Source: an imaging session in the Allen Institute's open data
# One film turns down inhibitory neurons near the surface of visual cortex

A mouse watched 55 different films, once each. Halfway through came one more film, played 20 times over. During that film a fifth of the inhibitory neurons recorded in its primary visual cortex dropped to a lower level of activity, and a tenth rose to a higher one. Most of the cells that fell lay close to the surface of the brain. They stayed down for 27 minutes and began to recover about two seconds after the film was replaced.

This looks like habituation, except that most of the change was already there on the first showing, before anything had been repeated. The cortex may have known this film from an earlier day, or something in its pictures may have divided the inhibitory cells as none of the other 55 films did.

## The circuit and the experiment

Cortical inhibition comes from several families of cells. Parvalbumin cells inhibit the cell bodies of excitatory neurons. Somatostatin cells inhibit their dendrites, and also inhibit other interneurons. VIP cells mainly inhibit somatostatin cells. Layer 1, roughly the outer 100 µm, has its own interneurons, including neurogliaform cells that slowly inhibit the dendritic tips where feedback from other areas arrives. Which family is active therefore helps decide which inputs an excitatory neuron listens to.

In this six-month-old male mouse, inhibitory neurons of all families were targeted with the calcium indicator jGCaMP8s. A two-photon microscope followed 527 cell bodies about 11 times a second, in eight planes 400 µm wide and 42 to 316 µm deep. This spans layer 1 and layer 2/3. The families cannot be told apart in these images, so every cell-type name attached to a result below is an inference. Percentage changes refer to a cell's fluorescence after subtracting the glow of the surrounding axons and dendrites, the neuropil. They are not firing rates.

The session belongs to a learning study but involved no task or reward. The mouse saw 28 films over 26 minutes, then an 81-second film 20 times, then 27 more films over 24 minutes. I call these the single films and the loop. The mouse ran on a disc for 62% of the time, typically at about 65 cm/s. The pictures themselves, the mouse's earlier viewing history and its pupil were not available.

The logged film times were two seconds early, as both the count of display frames and the cells' responses showed, and all times here allow for this. A change from one film to the next evoked a brief population response that peaked after about 0.2 seconds.

## 1. Interneurons move in opposite directions

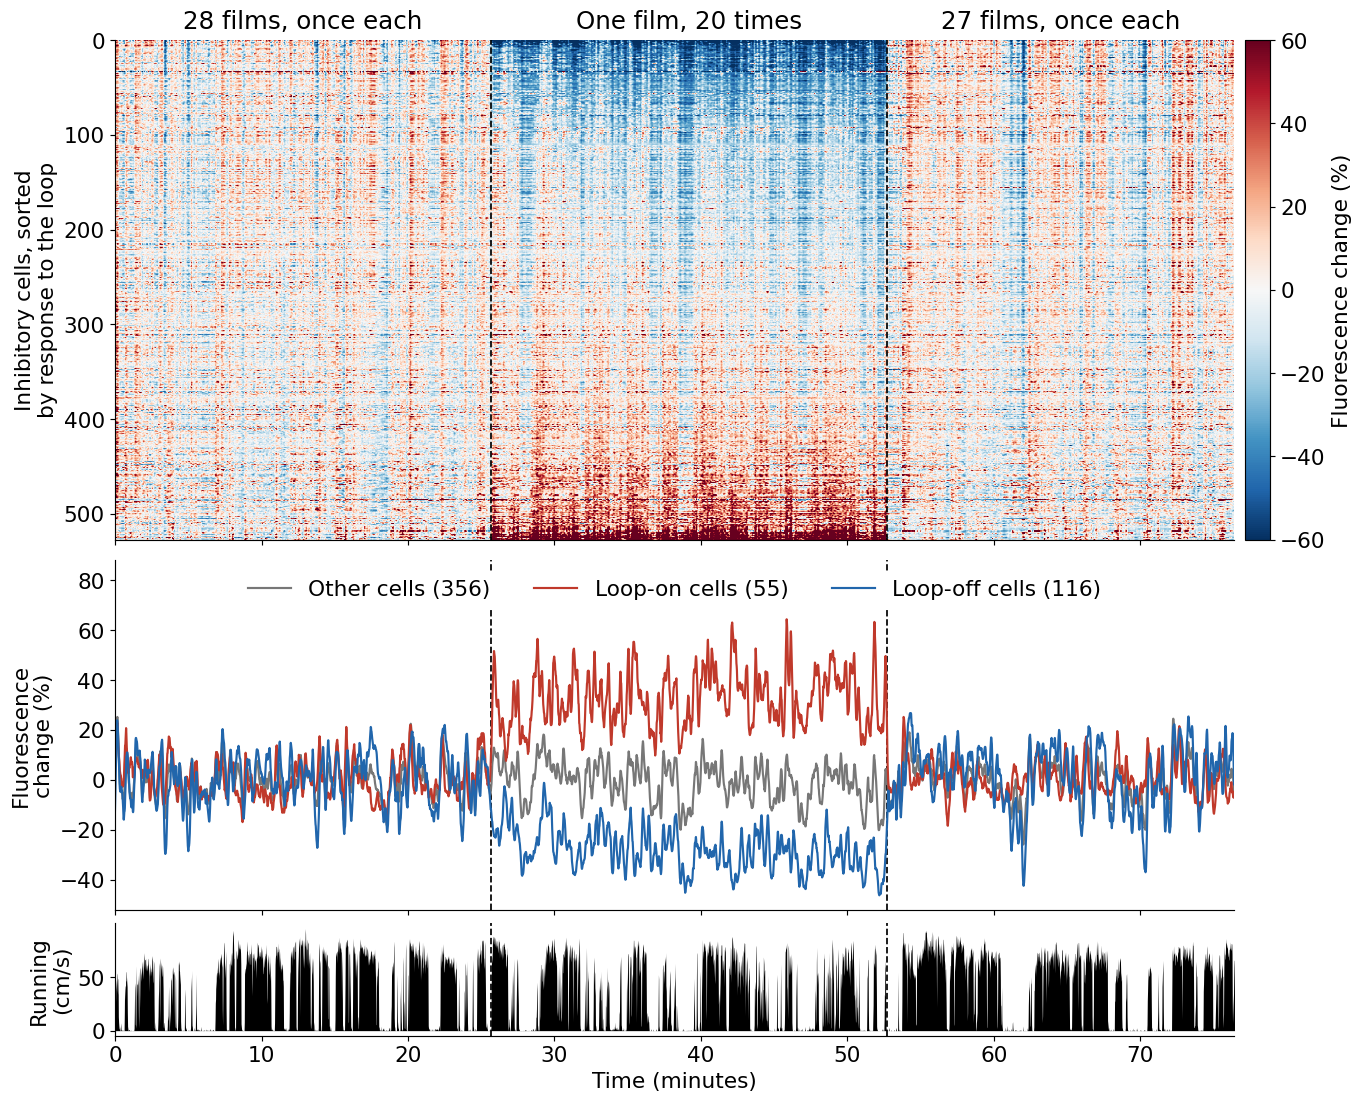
The figure shows all the cells through the session, with slow drift in brightness removed. Of the 527, 116 (22%) were at least 10% dimmer in the loop than in both the five minutes before it and the five minutes after, allowing for running. I call them loop-off cells, although they were turned down rather than silenced. Another 55 (10%), the loop-on cells, were brighter by a matching margin. The median change was 26% in each direction, and the extremes were a fall of 64% and a near doubling.

The two groups are the ends of a continuous spread. The other 356 cells typically moved about 5% one way or the other. The average over all cells fell by only 3%, which would have hidden most of the effect.

Chance does not produce such shifts. Imaginary boundaries placed among the single films yielded, on average, fewer than five loop-off cells and about one loop-on cell, and at most about 30 and 10. Drift was large: loop-off cells were a median 26% dimmer in the last block of films than in the first, and loop-on cells 19% brighter. But the switch was abrupt, and it reversed. A cell's step on entering the loop predicted its step back on leaving, 27 minutes later, with a correlation of 0.83.

The mouse ran somewhat less in the loop, 58% of the time against 62% before and 68% after. But loop-off cells fell by 23–28% when only running periods were compared, and by 20–26% when only still periods were. Loop-on cells rose by 24–30% in both states. The neuropil around the two groups changed by 3% or less. Neighbours within 40 µm were no more alike than other cells at their depth, which argues against a local optical cause.

The likeliest reading is that the film changed the balance between types of interneuron that lie intermingled in the same tissue.

## 2. The cells that fall are concentrated in and just below layer 1

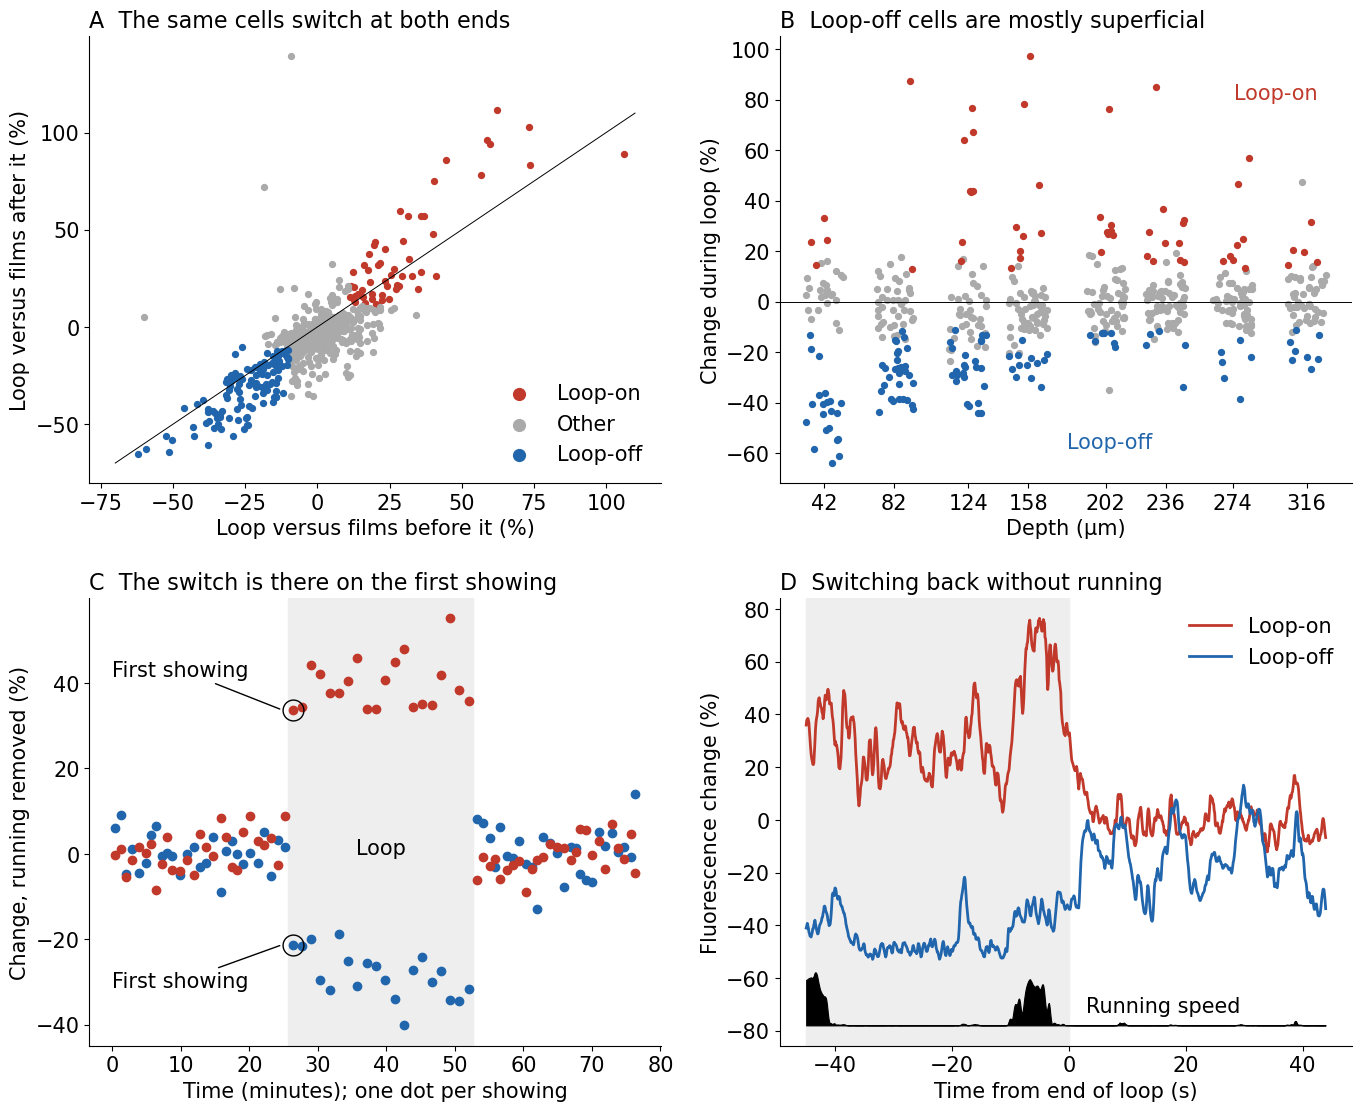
Panel A shows the agreement between the two ends of the loop, and panel B shows where the cells lay. Loop-off cells made up 41% of the cells at 42–124 µm (77 of 189), but only 10% of those at 202 µm and below (26 of 263). At 42 µm, well inside layer 1, the cells split almost in two. Twenty-one of the 48 were loop-off cells, with a median fall of 43%, while most of the others hardly moved. The neuropil there dimmed by 6%, against about 1% in the deeper planes, so the inhibitory axons and dendrites of layer 1 probably shared in the decline.

Loop-on cells leaned the other way. They were 5% of the cells in the top two planes and 12% of those below. At 202 µm and below, rises and falls roughly cancelled.

A known circuit could produce this arrangement. In auditory cortex, somatostatin cells tightly control the sensory responses of layer 1 interneurons marked by the gene NDNF (Neuron, 2018; PMC6226614). In visual cortex, somatostatin and VIP cells inhibit each other. My guess is that many loop-on cells are somatostatin cells, and that they hold down layer 1 cells and upper VIP cells.

The single films give this guess only weak support. With running accounted for, loop-off cells fluctuated together from second to second, with a mean pairwise correlation of 0.32, against 0.17 among the cells in neither group. They thus behave as a group outside the loop too. But their correlation with loop-on cells was about zero. That stands out in a population where most pairs correlate positively, yet it is no see-saw. The two groups could simply receive different inputs.

## 3. The switch precedes any repetition

Panel C follows the most strongly affected cells, 107 that fell and 34 that rose. They were picked only by their change at the end of the loop, so the beginning is an independent test. On the very first showing, the falling cells were already 21% below their usual level and the rising cells 34% above it. None of the 55 single films came close. Those ranged from −13% to +14% for the first group and from −9% to +9% for the second. The mouse ran through most of that showing, but the split remained against earlier running periods alone, at −22% and +25%.

No single scene was responsible. In every nine-second stretch of the film, averaged over showings, the falling cells were down by at least 24% and the rising cells up by at least 27%.

Repetition may have added something. The fall deepened from 21% in the first three showings to 33% in the last three, whereas the rising cells showed no clear trend. This slow part is less secure than the step, since drift or waning alertness could contribute.

The return was quick (panel D). The mouse had stopped running about three seconds before the loop ended, and did not run again for some 45 seconds. Between 1.5 and 2.5 seconds into the next film, loop-off cells jumped from 32% below their single-film level to 6% below it. They then fluctuated around a raised level. The cells in neither group jumped about half as far at the same moment, so a particular scene may have set the timing of this one event. Loop-on cells were back at their single-film level within four seconds, although the end of the run contributed to their decline.

A state that appears on the first showing and lifts within seconds is unlikely to be fatigue of cells or synapses. It is more probably held in place, moment by moment, by what is on the screen.

## 4. The boost from running shrinks and grows with the cells' level

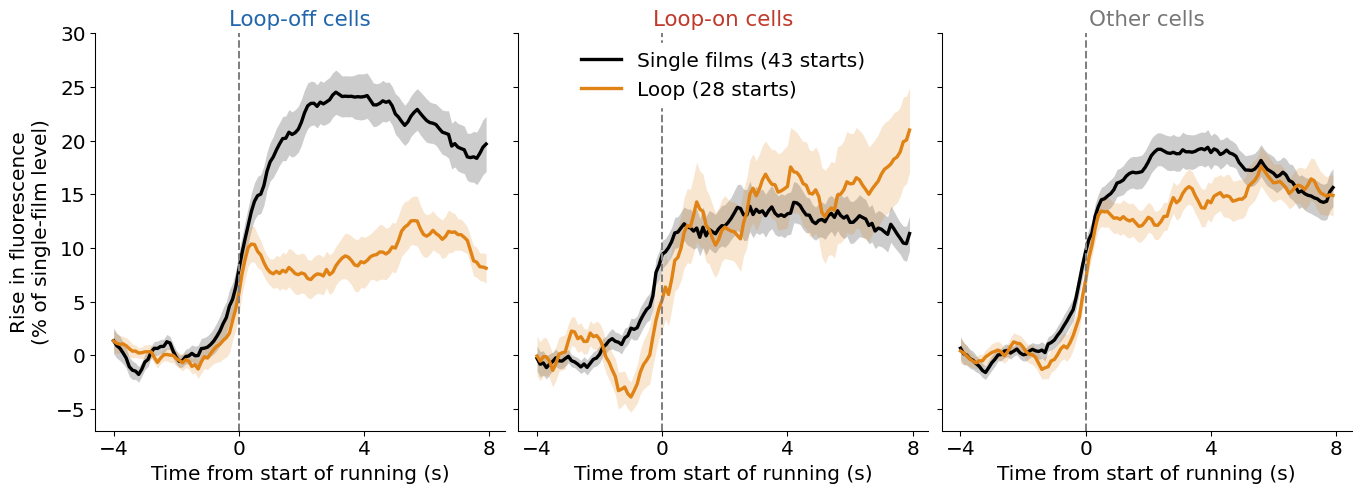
Running raises the activity of all the main interneuron families during visual stimulation (eLife, 2016; PMC5030095). Here 418 cells (79%) were reliably more active when the mouse ran. For loop-off and loop-on cells, the size of that boost depended on the film.

The figure shows the start of running after at least five seconds of rest, with standard errors shaded. During the single films, loop-off cells climbed by 23% of their single-film level over the next few seconds. The figure was 24% before the loop and 20% after it. During the loop they began the same climb but stalled within about half a second, and held at only 8%. Runs were slightly slower in the loop, 41 against 48 cm/s, but the loss remained at matched speeds.

Most of this loss follows from the cells being less active to begin with. Even a quiet cell glows, and counted from each cell's dimmest level, the loop roughly halved the activity of loop-off cells. A start of running multiplied that activity by about 1.6 in the single films and 1.4 in the loop, much as in the cells in neither group (1.5 and 1.4).

Loop-on cells began a run alike in both conditions, rising by 13% and 14%. Over whole runs, however, their boost grew from about 5% in the single films to 14% in the loop, while their activity above the dimmest level doubled. The remaining cells lost a little at the start of a run, going from 18% to about 14%, but nothing over whole runs.

The superficial loop-off cells could also still be excited. They produced 35 large joint bursts during the loop, over and above their regular response to the film. Of these, 54% came within three seconds of a start or stop of running, against 33% expected by chance. Eye movements or brief surges of arousal are possible triggers.

The simplest reading is that the film sets how strongly each cell is driven, and running multiplies that drive. Inhibition from loop-on cells might help to stall the climb, but no separate block of the running signal is needed.

## 5. Nearly every interneuron follows the film, the deep ones best

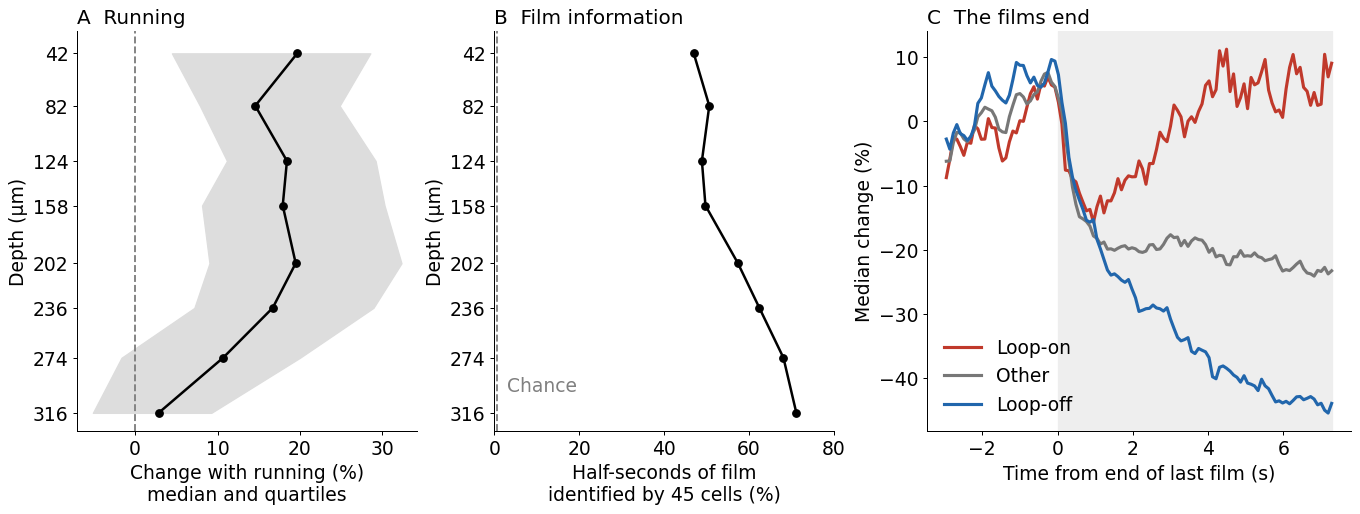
No sizeable group of cells ignored the screen. All 527 repeated their time course across showings better than time-shifted controls, and 526 still did once running and neuropil were accounted for. The median correlation between two showings was 0.34, and fewer than 3% of cells fell below 0.1. Running itself was not reliably tied to moments in the film.

Even loop-off cells kept following the scenes, with a median correlation of 0.30, against 0.43 for loop-on cells. The loop lowered their level without cutting them off from vision.

Together, the interneurons identified the exact half-second of the film in 87% of cases, on showings not used to learn the patterns. Chance is 0.6%. Patterns from the first ten showings identified the last ten just as well, at 89%, so the code for the scenes held steady through the loop.

The balance between running and vision changed with depth (panels A and B). Running raised the median cell by 15–20% at every depth down to 236 µm, but by 11% at 274 µm and only 3% at 316 µm. Film information went the opposite way. Sets of 45 cells identified the half-second in 47% of cases at 42 µm and in 71% at 316 µm, although the deep signals were noisier.

Cells that were less active during running made up 23% of the two deepest planes, against 5% at 202 µm and above. The deep ones clearly failed to join the general rise. Whether they were truly suppressed is less certain, since their uncorrected fluorescence stayed flat while the surrounding neuropil brightened by 7%.

A changing mix of cell types probably underlies this gradient. Work that identified interneurons by their genes found that a major parvalbumin type is most active at rest, whereas types with more axon in layer 1 are most active during arousal (Bugeon and colleagues, Nature, 2022; PMC9279161). The deep planes probably hold more parvalbumin cells, and they lie nearer the main thalamic input.

## 6. When the films stop, the same groups part again

The recording continued for seven seconds after the last film, presumably with a blank screen (panel C). All three groups dropped together for about a second, and then separated. The cells in neither group levelled off about 20% down. Loop-off cells kept sinking and averaged 38% down from two seconds onward. Loop-on cells recovered to their previous level within about four seconds, with no film playing.

Across cells, the change at the ending resembled the change in the loop, with a rank correlation of 0.53. About 3% of ordinary moments in the single films reached a similar likeness. The ending was also a single event, and the mouse was speeding up until the running record stopped two seconds in, so it deserves less weight than the other findings. But the seven seconds before the first film ordered the cells in a similar way, with a correlation of 0.42.

This suggests that loop-off cells depend on continuing visual drive, while loop-on cells can stay active without it. That sits awkwardly with my guess about cell types, since in darkness running excites VIP cells but few somatostatin cells (eLife, 2016; PMC5030095).

For the superficial cells, the loop resembled a partial loss of the picture. Among cells that lost more than 30% at the ending, the 70 in the top three planes lost a median of 42% then and 29% in the loop. The 91 in the bottom four planes lost 39% at the ending but only 5% in the loop. The looped film thus sustained these deep cells almost as well as any other, but the superficial ones much less.

## Memory, or a different kind of picture?

Other work makes memory an attractive explanation. When mice see the same grating over several days, somatostatin cells in layer 4 of visual cortex become more active to it and parvalbumin cells less active. The signs of recognition emerge within seconds of the stimulus appearing (Journal of Neuroscience, 2021; PMC8287992). VIP cells are driven by novel natural images and suppressed by familiar ones (eLife, 2020; PMC7043888). If this mouse had met the looped film on earlier days, the switch could be recognition, and layer 1 would be especially sensitive to novelty.

Image content is a serious rival. VIP and somatostatin cells prefer opposite ranges of contrast (eLife, 2020; PMC7591255), so a film with unusual contrast, scale or motion could divide them with no memory involved. The likeness between the loop and the ending points towards a weaker stimulus. The undiminished drive to deep cells points away from one, as does the fact that the effect lasted through every part of the film. The looped film was listed apart from the others as a test film, so it may have been reused across days, made differently, or both. This session cannot decide. Nor can it exclude a form of arousal that running does not reveal. Looping a different film, known to be new to the mouse, would be the direct test.

What this one mouse does show is that about a third of the interneurons recorded in upper visual cortex can shift their working level according to which film is playing, and hold it for nearly half an hour while still following the scenes. If the guesses about cell type are right, some of the inhibition on excitatory dendrites passed from layer 1 cells to somatostatin cells, and back again within seconds.

